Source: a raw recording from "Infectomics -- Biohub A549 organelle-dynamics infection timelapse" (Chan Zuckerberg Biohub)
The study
Live A549 human lung adenocarcinoma cells carrying fluorescent reporters are imaged in 3D over time on a correlative label-free and light-sheet microscope, with or without virus, to record organelle dynamics during infection. With this marker the archive holds 30 fields with Zika virus (five wells) and 6 uninfected control fields (one well).

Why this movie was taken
It is one field of the collection, from well B4, Zika virus at MOI 5; it was not chosen for what it shows and may be uneventful. Left panel: fluorescence, green = TOMM20 (mitochondria), magenta = pAL17 (viral infection reporter). From general knowledge, not the record, flavivirus sensors of this kind are anchored in the endoplasmic reticulum and move into the nucleus once the viral protease cuts them. Right panel: label-free phase of the same field, one plane. 61 frames, 30 min apart, from 5 h to 35 h after infection (taking the archive's 'hours post perturbation' as the first frame); 0.227 µm per pixel. Fluorescence is a projection that may not span the cells' whole depth, shown at gamma 0.7 with fixed contrast; the brightest parts can saturate. There is no correction for bleaching, drift or focus. Fields of one well can overlap.

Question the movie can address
Do the mitochondrial signal, the distribution of the infection reporter and the appearance of the cells change over these 30 h, and if so when and in which cells?

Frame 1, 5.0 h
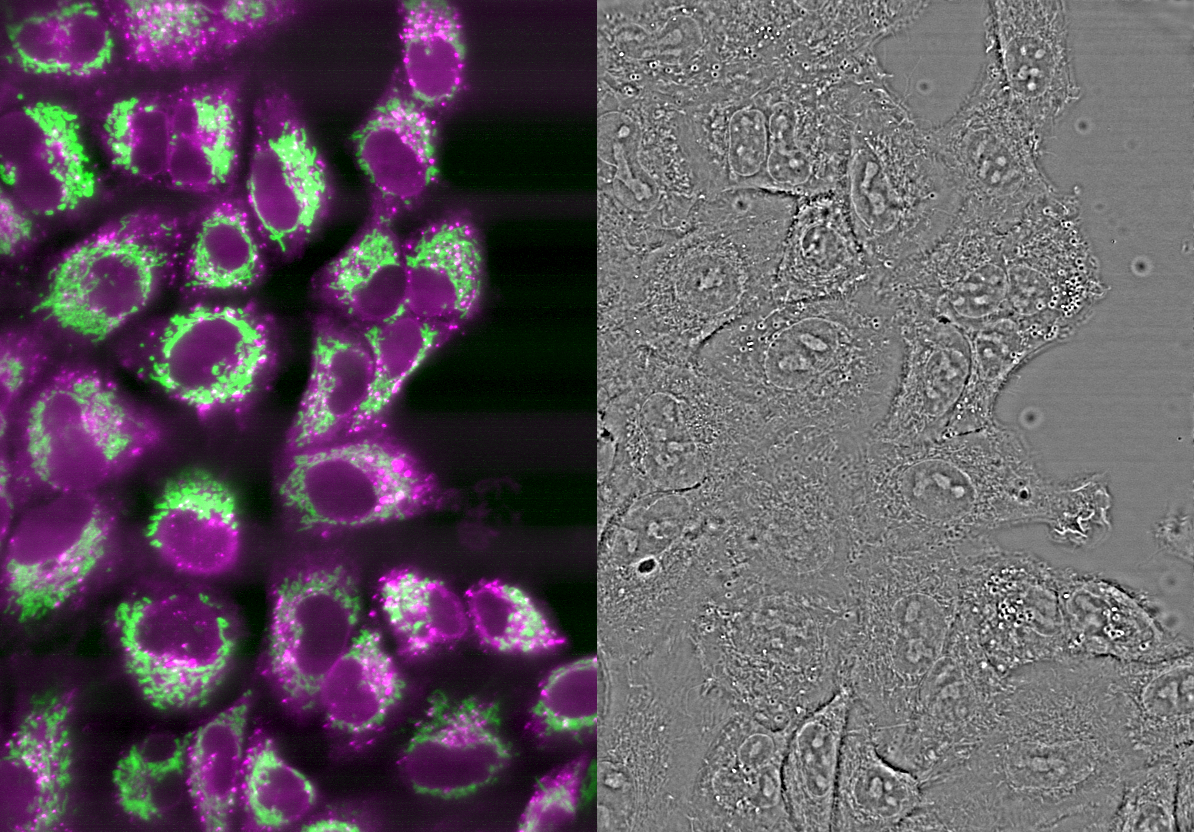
These A549 lung epithelial cells form a sheet with a free edge, and at 5 h after Zika virus was added they still look healthy. In other work, Zika enters by endocytosis and its RNA genome is translated at the ER. The viral protease NS2B-NS3 then cuts the polyprotein, and replication compartments bud into ER membrane beside the nucleus, where mitochondria are also dense. TOMM20, an import receptor on the mitochondrial outer membrane, reports how that network is arranged. pAL17 probably reports protease activity by moving from the ER into the nucleus, so the movie can test which cells become infected, when, and whether their mitochondria reorganise.

For now, mitochondria form tubules and short rods that ring the nucleus or gather on one side of it. TOMM20 brightness differs between neighbours, probably through unequal reporter expression. pAL17 already gives a smooth, moderate nuclear signal in nearly every cell, along with cytoplasmic puncta that may be reporter held in lysosomes or aggregates. Because this nuclear signal is so uniform, it is more likely baseline than cleavage, and a later rise is what would count. Phase shows spread cells with intact nuclei and clear nucleoli; a few near the edge are packed with vesicles or droplets, and one extends a ruffled protrusion into open space.

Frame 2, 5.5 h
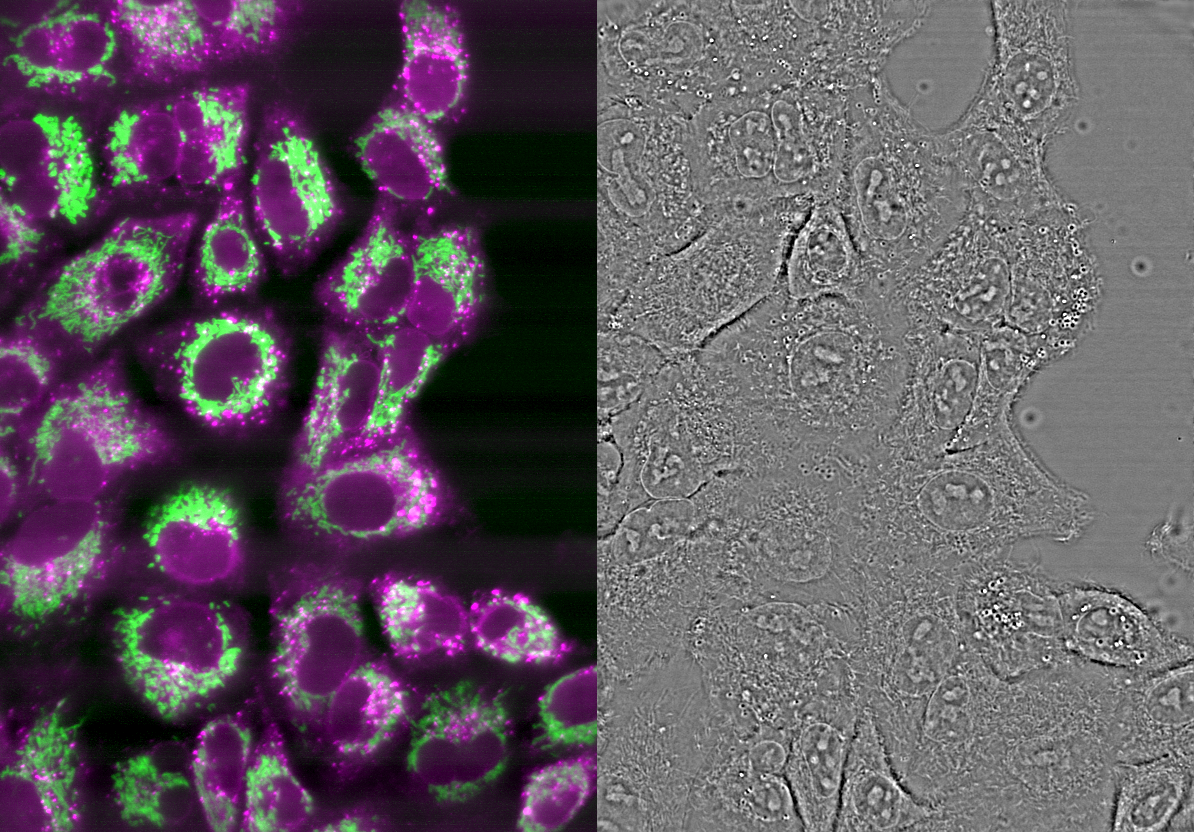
The cells are remodelling their edges and organelles, with no sign yet of a viral response. Nuclear pAL17 stays about as bright as before in nearly all cells, so nothing here suggests that NS2B-NS3 has begun cutting the reporter. That fits an early stage of infection, but it doesn't show which cells are infected.

At the free margin, the cell that had extended a ruffled protrusion has lost the ruffle and now ends in a smoother, tapered lamella. This is probably actin-driven protrusion giving way to retraction, which is ordinary for an edge cell. Its neighbour's vesicles or droplets now lie strung along the outer border.

In the centre of the sheet, one cell's mitochondria form a rounder, more compact ring around the nucleus, with pAL17 puncta just outside it. Other cells keep tubules and rods. Motor-driven transport or a change in cell shape could explain this in half an hour, so one compact cell is not evidence of infection.

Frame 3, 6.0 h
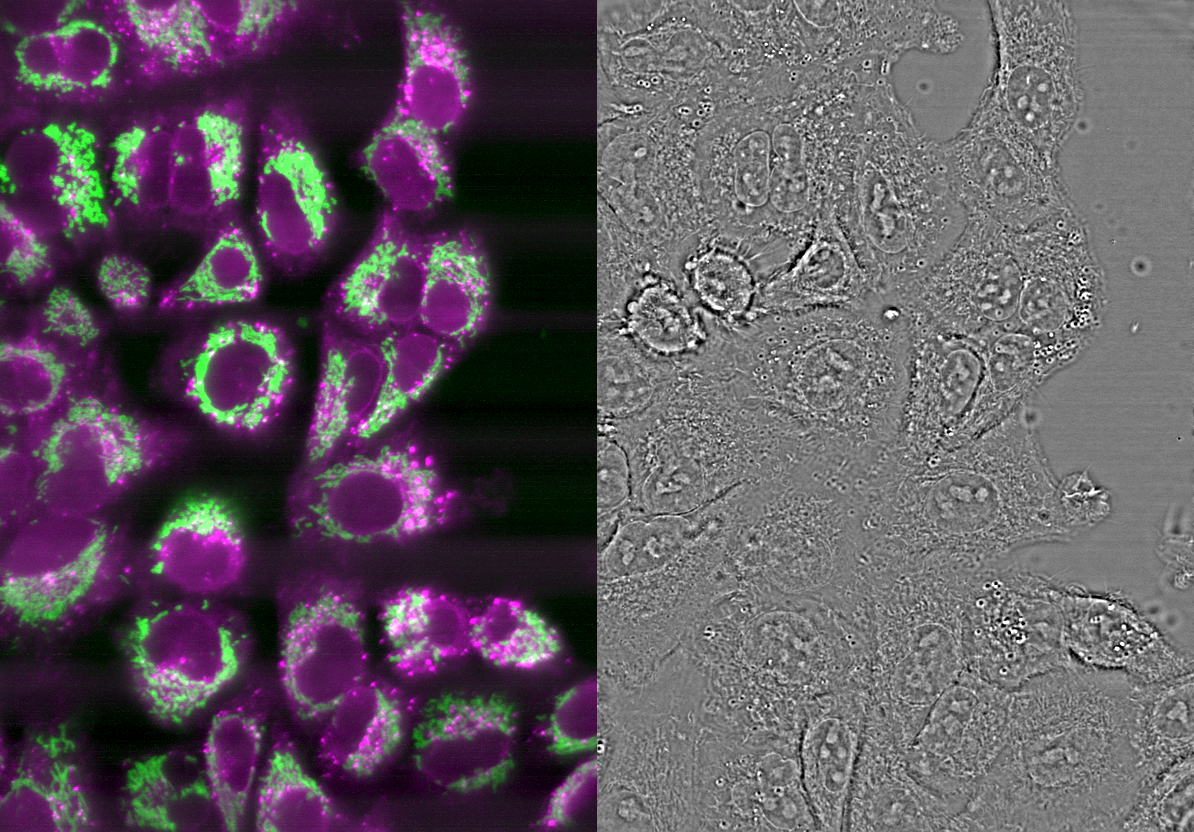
One cell in the upper left of the sheet has divided. At 5.5 h it was a large, spread cell with long mitochondria radiating around a central, puncta-rich zone, and phase showed no distinct nucleus or nucleoli, so it was probably already entering mitosis. Two small, rounded cells now sit close together in its place, with fine fibres around their borders, probably retraction fibres still holding the substrate. Each daughter has received a share of short mitochondria, and neither has a clear nucleus in the fluorescence yet. Their TOMM20 looks dimmer, perhaps because rounded cells reach outside the projected depth. The spindle stages fell between frames.

The small neighbour has become triangular and extends a tapered process toward the daughters, probably into space freed by the rounding. At the free margin, the tapered cell has formed a new ruffled tip, so its retraction was brief. Nuclear pAL17 remains at baseline, with no convincing sign of viral protease activity.

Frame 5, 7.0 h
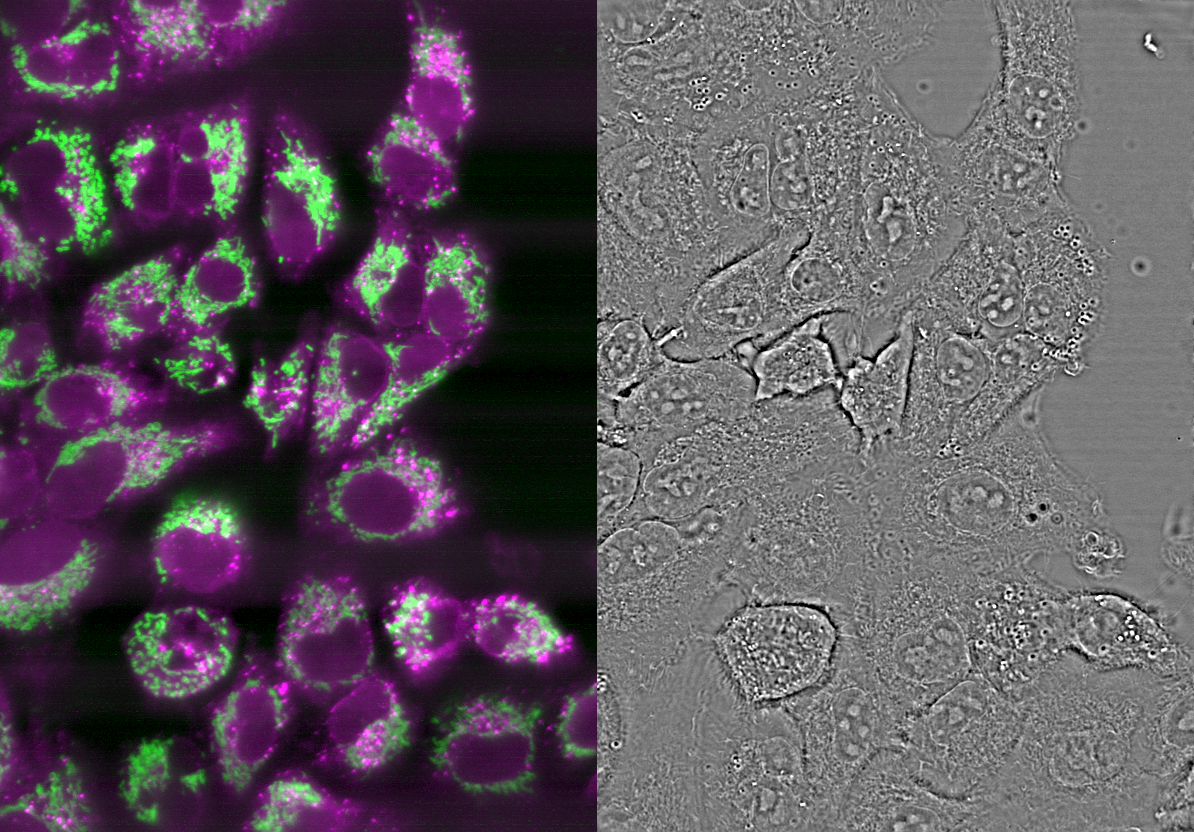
The sheet is still proliferating, and a second cell has divided. The central cell with the compact mitochondrial ring rounded up at 6.5 h, when its smooth nuclear pAL17 signal disappeared and puncta entered the central area, as expected once the nuclear envelope breaks down and reporter disperses. By 7.0 h two small, angular daughters share its mitochondria, with no clear nuclei in fluorescence yet. The ring noted at 5.5 h was therefore probably preparation for mitosis.

The first pair recovered quickly: their mitochondria had become longer tubules by 6.5 h, and both have since flattened, with nuclei visible in phase. Their TOMM20 brightened as they spread, supporting the idea that rounding had put part of the network outside the projected depth.

In the lower part of the sheet, another large cell has contracted, lost its distinct nucleus and scattered its mitochondria into short pieces, so it is probably entering mitosis. Interphase nuclei keep baseline pAL17, giving no evidence of viral cleavage.

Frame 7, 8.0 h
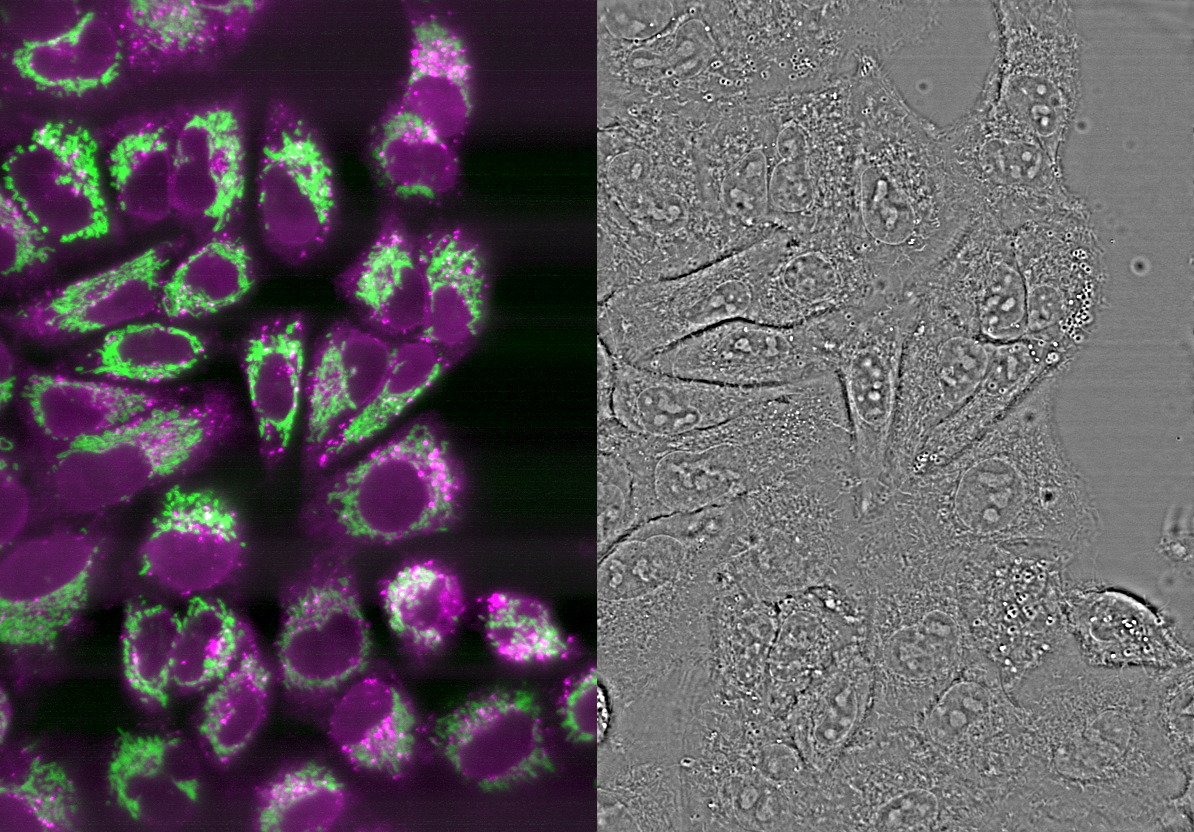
The third division, which the 7.0 h frame anticipated, is now complete. By 7.5 h the contracted cell in the lower sheet had become two angular daughters with bright pAL17 clusters inside rings of mitochondria. By 8.0 h both have flattened, with smoother nuclear areas showing and a cluster remaining in one daughter. Their mitochondria again line the nuclei.

The central daughters rebuilt their nuclei even faster. Nuclear outlines appeared by 7.5 h, and by 8.0 h both cells have clear nucleoli, brighter perinuclear TOMM20 and elongated bodies that have moved apart. Smooth nuclear pAL17 has returned to roughly the neighbours' level, probably because a soluble, import-competent reporter fraction re-enters once the envelope closes. Such a post-mitotic rise should not be read as viral cleavage.

At the free margin, the vesicle-rich cell has contracted and pulled away from its neighbour, with puncta and mitochondria crowded together. This could be motility or early stress. Other nuclei show no rise in pAL17.

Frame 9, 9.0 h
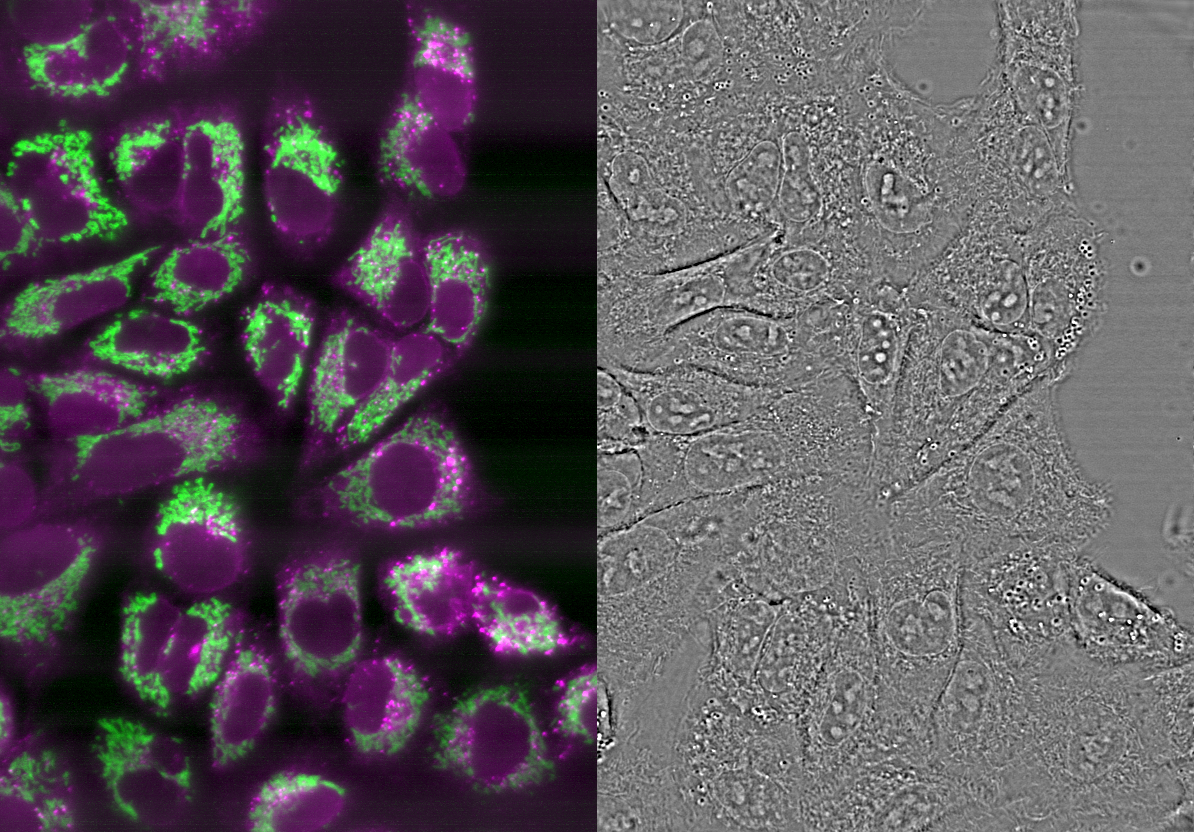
The cells are reorganising after division and holding their place in the sheet, still with no sign of a viral response. In the lower pair of daughters, the mitochondria have shifted from rings to bands along the outer, far sides of the two nuclei, which now face each other, with only a thin mitochondrial strand between them. Microtubule-based transport as the daughters flatten would probably explain this. One daughter keeps its pAL17 cluster.

The contracted, vesicle-rich cell at the free margin has respread and by 8.5 h was touching its neighbour again. Its recovery makes motility more likely than early stress, although its vesicles and puncta remain.

The narrow central cell has drawn in its long trailing process and shortened, and mitochondria now cross over its nucleus, which keeps clear nucleoli. This looks like ordinary tail retraction.

Interphase nuclei hold baseline pAL17, so by 9 h no cell shows detectable protease cleavage, which doesn't exclude infection below the reporter's threshold.

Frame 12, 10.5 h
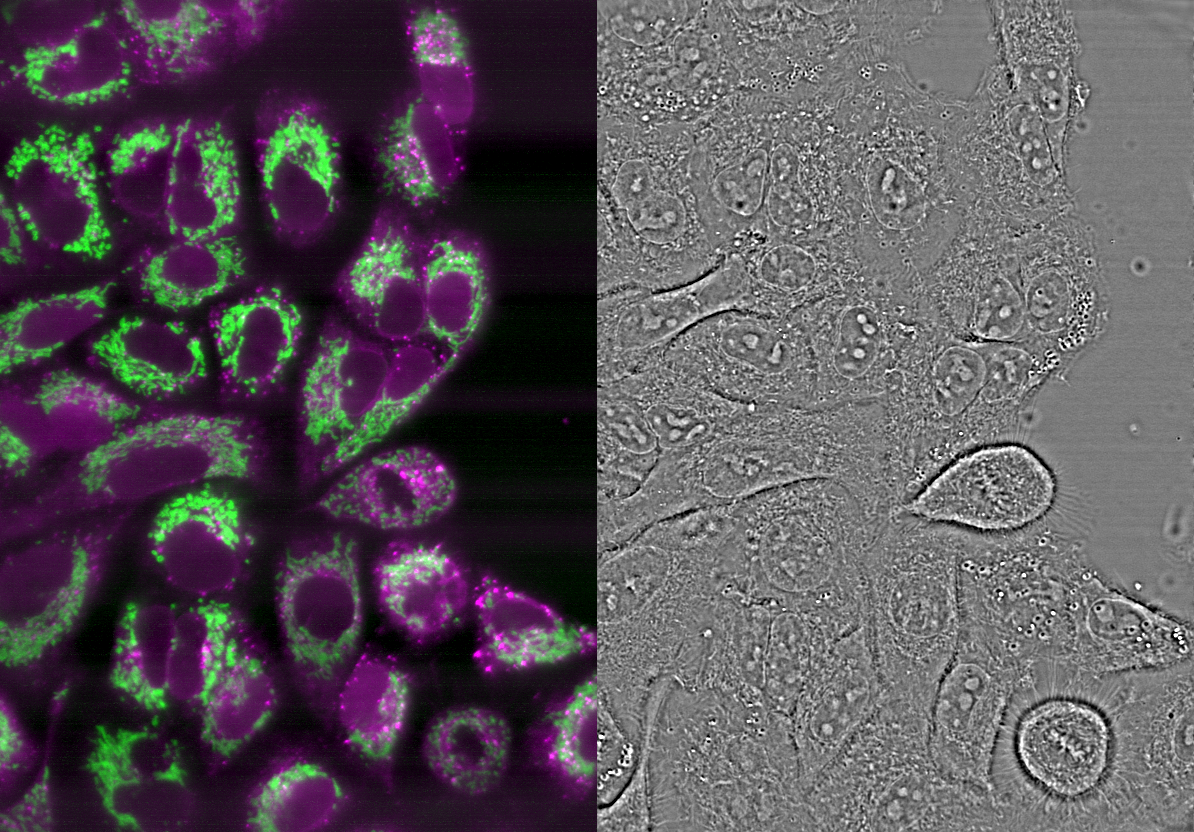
Two more cells have entered mitosis almost together, so the sheet is still cycling 10.5 h after virus was added. At 10.0 h the large margin cell and the large cell in the lower sheet were both spread, with intact nuclei. Half an hour later the first has contracted into a teardrop still anchored by its tail, and the second is a sphere edged with retraction fibres. In both, the smooth nuclear pAL17 is gone, as expected after envelope breakdown, and short mitochondria surround a central zone, probably spindle and chromosomes. A bar in phase across the sphere looks like a metaphase plate. In the teardrop, pAL17 puncta that had clustered beside the nucleus are now scattered.

The lower daughters' pAL17 cluster has broken up, and puncta now lie mostly with their outer mitochondria. The narrow central cell has broadened, and its mitochondria have cleared from over the nucleus into a ring, consistent with respreading. No interphase nucleus shows a convincing pAL17 rise.

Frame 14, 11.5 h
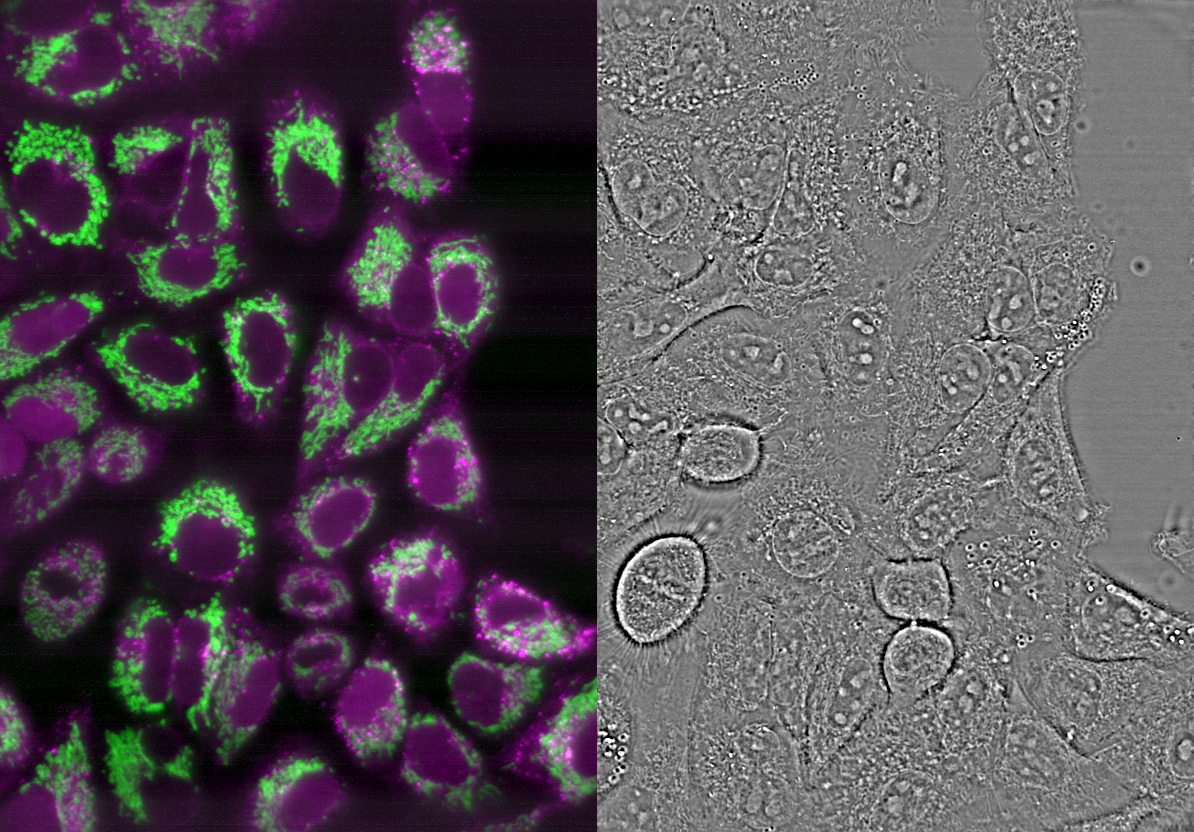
The sheet is in a burst of division, which argues against any general cell-cycle arrest by 11.5 h. Both cells that were mitotic at 10.5 h had divided by 11.0 h. By 11.5 h both pairs have flattened, with nuclei back in phase and smooth pAL17 refilling them, as after earlier divisions. The teardrop's outer daughter received more of the bright puncta, so these bodies were shared unevenly.

The oval-nucleus cell in the centre went from spread to rounded by 11.0 h, with a bar free of mitochondria across its middle, probably the metaphase plate. By 11.5 h it is two touching daughters on either side of that plane. The large crescent-shaped cell to its left contracted at 11.0 h and has probably divided too, although only one daughter is still clearly round. A further large cell at lower left has now rounded, with a plate-like bar in phase.

Two nuclei with no recent division give the first hint of cleavage. An oval one in the lower sheet is about 45% brighter than at 9 h, and one at the left edge is about 20% brighter and now exceeds its own cytoplasm, while most interphase nuclei hold steady or fade. Mitosis can't explain this; an early viral protease signal is possible.

